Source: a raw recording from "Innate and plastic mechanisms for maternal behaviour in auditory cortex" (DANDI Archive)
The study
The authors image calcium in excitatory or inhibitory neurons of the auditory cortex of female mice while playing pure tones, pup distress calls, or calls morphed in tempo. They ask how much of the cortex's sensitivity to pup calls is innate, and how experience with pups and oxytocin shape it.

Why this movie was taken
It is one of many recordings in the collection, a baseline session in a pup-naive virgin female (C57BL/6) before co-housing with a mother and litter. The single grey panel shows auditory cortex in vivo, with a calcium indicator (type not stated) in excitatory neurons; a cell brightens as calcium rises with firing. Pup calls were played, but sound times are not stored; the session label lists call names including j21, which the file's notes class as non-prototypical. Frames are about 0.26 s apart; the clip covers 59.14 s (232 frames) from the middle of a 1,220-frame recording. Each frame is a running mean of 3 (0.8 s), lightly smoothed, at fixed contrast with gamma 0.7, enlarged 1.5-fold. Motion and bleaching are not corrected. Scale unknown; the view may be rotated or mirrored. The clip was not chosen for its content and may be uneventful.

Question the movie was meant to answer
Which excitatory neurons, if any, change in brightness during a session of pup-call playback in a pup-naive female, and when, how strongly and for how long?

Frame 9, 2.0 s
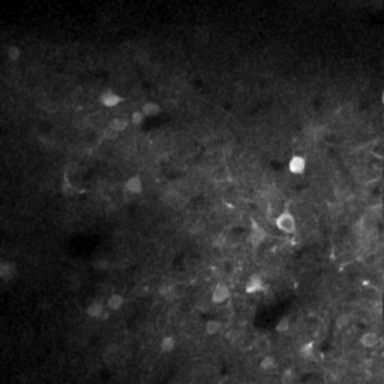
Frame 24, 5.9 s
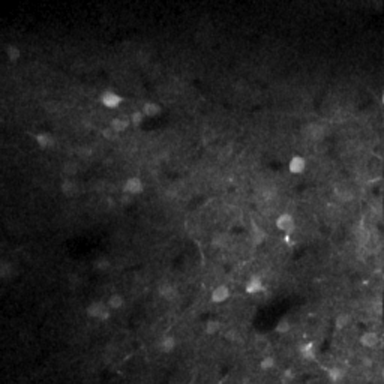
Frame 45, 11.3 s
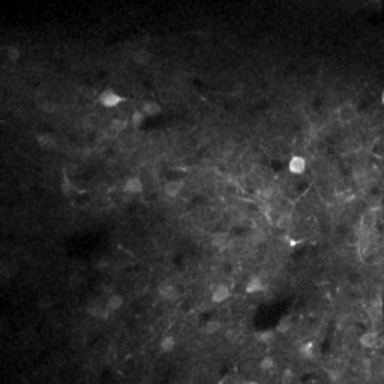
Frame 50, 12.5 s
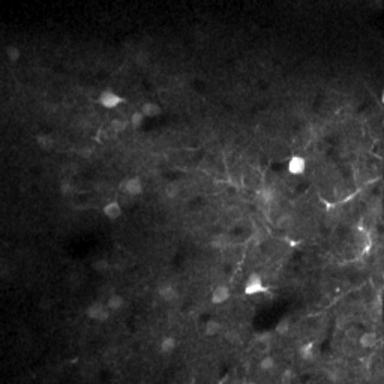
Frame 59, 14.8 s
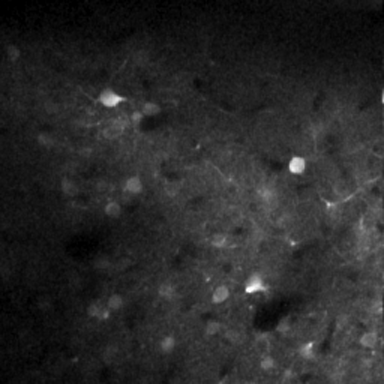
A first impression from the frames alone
Shared episodes of neuronal firing recur about every 10 s. Frames: the shared onsets noted separately begin near 1.8 s (first bursting cell), 11.3 s (round and irregular cells, mid-field arbor), 22.8 s (first cell again, scattered neurites), 31.5 s (multipolar, irregular, angular and ring cells), 43.0 s (round and multipolar cells) and 51.7 s (oval cell's neighbour, irregular neuron, arbor). The gaps are roughly 9 to 12 s, although different cells take part. The notes called these loose episodes and did not point out the spacing. Known: stimulus schedules and infraslow arousal or vascular rhythms can all have periods near 10 s. Inference: this pacing could carry the hidden call schedule. Caution: the onsets were chosen by eye, there are only six, and other bursts fall between them (15, 27, 35, 41, 45, 48, 54 s).

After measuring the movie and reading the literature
Brain-cell bursts show no proven ten-second rhythm
In a mouse's hearing cortex, bursts of brightening do occur at the six times the first reader listed, but 19 bursts can be counted in the minute, about three seconds apart, and a ten-second beat that might reveal the hidden sound schedule cannot be established from this clip.

The tests that would decide this, the full 1,220 frames and the sound times, could not be run, and the paper could not be opened.

In this pup-naive mouse, cells and neurites in auditory cortex brighten in bursts. A rise in the fraction of tissue brightening is present at or near six of six listed times, and frames show the ring-shaped cell, mid-field arbor, multipolar cell and irregular neuron among those involved. That many separate cells join each burst is less certain. Forty-one spots cluster beyond chance (variance ratio 1.44), but some spots belong to one cell: merging correlated spots removes the excess (p about 0.6), while thinning by distance leaves a small one (ratios 1.13-1.27, p 0.147 to 0.02).

The rhythm is not established. The six are drawn from 19 detected events with a median gap of 3.07 s, and three omitted events are stronger than the listed one at 43.3 s, though one of them coincides with motion. Autocorrelation at 8-13 s gives p=0.26 and folding p=0.068 within 9-12 s. Other results lean towards the reader: spot onsets give p=0.014 near 11 s, about 0.01 in some settings but up to 0.32 in others. The exact chain is stronger than in shuffled trains (p=0.002), but its window was fitted to it, and 94% of shuffles contain some such chain. With a fixed window a 10 s chain gives p about 0.05, and 0.27-0.35 once other periods are allowed. I therefore call it unproven, not absent: six cycles in a minute are too few, and injected weak beats were mostly missed.

Could the calls set the pace? Recording lengths fit 40-frame trials of 10.24 s, by my arithmetic only. The tone session's best tile period is 5.15 s (p=0.039), and two other call sessions hint at 10.15-10.35 s; spot onsets support neither. Phase by raw frame number does not agree across five call movies (p=0.30); two from this mouse agree (p=0.003), but I chose that pair afterwards. Arousal can move cortical firing at 0.1 Hz and below (PMC6458908), but no pupil was recorded. Movement fits poorly: its peaks fall elsewhere. Averaging three frames blurs onsets but would not create a 10 s beat.

Verdict: bursts seen at all six times; a ten-second spacing most likely made by choosing six of 19; cause and link to sound untested.

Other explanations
(1) Sound trials every 40 frames (10.24 s), about 20-25%. For: 1220 = 20+30x40 and 820 = 20+20x40 (my arithmetic, not documented); fold peaks at 10.15-10.35 s in 699, 698, 950 and a best period of 5.15 s, near 20 frames, in the tone session (p=0.039) [16]; 699 and 698 agree in raw-frame phase (p=0.003) [20]. Against: that pair was chosen afterwards; 5 call movies give p=0.30, the 4 pup-call sessions 0.19, the 3 with fold hints 0.37 [20]; by spot onsets the pair prefers 42-43 frames, and the tone session's top periods are 33-34 frames [23]; tile autocorrelation near 10.24 s is slightly negative in 699 [13].
(2) Spontaneous arousal or infraslow fluctuation, about 10%: known in principle (PMC6458908 [27]); no pupil or running record, so untested.
(3) Vasomotion or movement, under 5%: motion peaks do not match the six onsets [1]; masking 48-50 s hardly changes the result [26]; somata and dendrites light up one by one [24]. Bulk motion was registered; axial motion was not measurable.
(4) A 20.5 s stimulus-list repeat, about 5%: p=0.155 over lags and dependent on the 11 s burst [13, 26]. The 2.3/23.0 s picture match (r=0.79, the best of all pairs) is visibly dominated by one ring-shaped cell [24, 26].

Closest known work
Nearest opened: PMC6458908 (passages): mouse prefrontal population rate is coherent with pupil-linked arousal at 0.1 Hz and below; same time scale, but another area, no sounds, no fixed beat. What is left as new here: nothing established. Others opened at passages: PMC11383378, two-photon auditory cortex with tones at 6-8 s intervals, showing trial schedules of this order are routine, other lab and stimuli; PMC8853659, human pupil and MEG, background; PMC5928246, spontaneous and sound-evoked dendritic transients in auditory cortex, no 10 s claim; PMC8387235, same topic and named as a lead, none of the searched terms found. Not opened, abstracts only: PMC12866753 (spontaneous versus sound-evoked spaces) and PMC6737089 (avalanches in auditory cortex).

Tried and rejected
Tile autocorrelation with segment shuffle and pattern-lag correlation (13); period scan (16); raw-frame phase across movies (20); spot onsets with circular shifts (23); threshold, spot-number, burst- and motion-removal sweeps (26); same-cell merging and fitted chain test (30); fixed-window chain test with period search, and distance thinning in all 6 movies (31). Rejected as post hoc: NV115 phase agreement (p=0.003), 20.5 s lag (0.009), fitted chain (0.002). Power: 5 synchronous spots injected every 40 frames were detected in 95% of 20 trials, 3 in 25%, none in 5% (26), so a weak beat could be missed. The tone session is only a tentative positive control: its 5.15 s period is clear in the tile signal, not the top in spot onsets (23). EXCERPTING: about six cycles in 59 s of a 312 s recording cannot fix a 10 s period; the 3-frame mean (0.8 s) blurs onsets and shapes short lags, but cannot itself make a 10 s beat. Motion masking in a check left only 5 of 230 frames in 950 and 38 in 611, so those entries carry no weight.

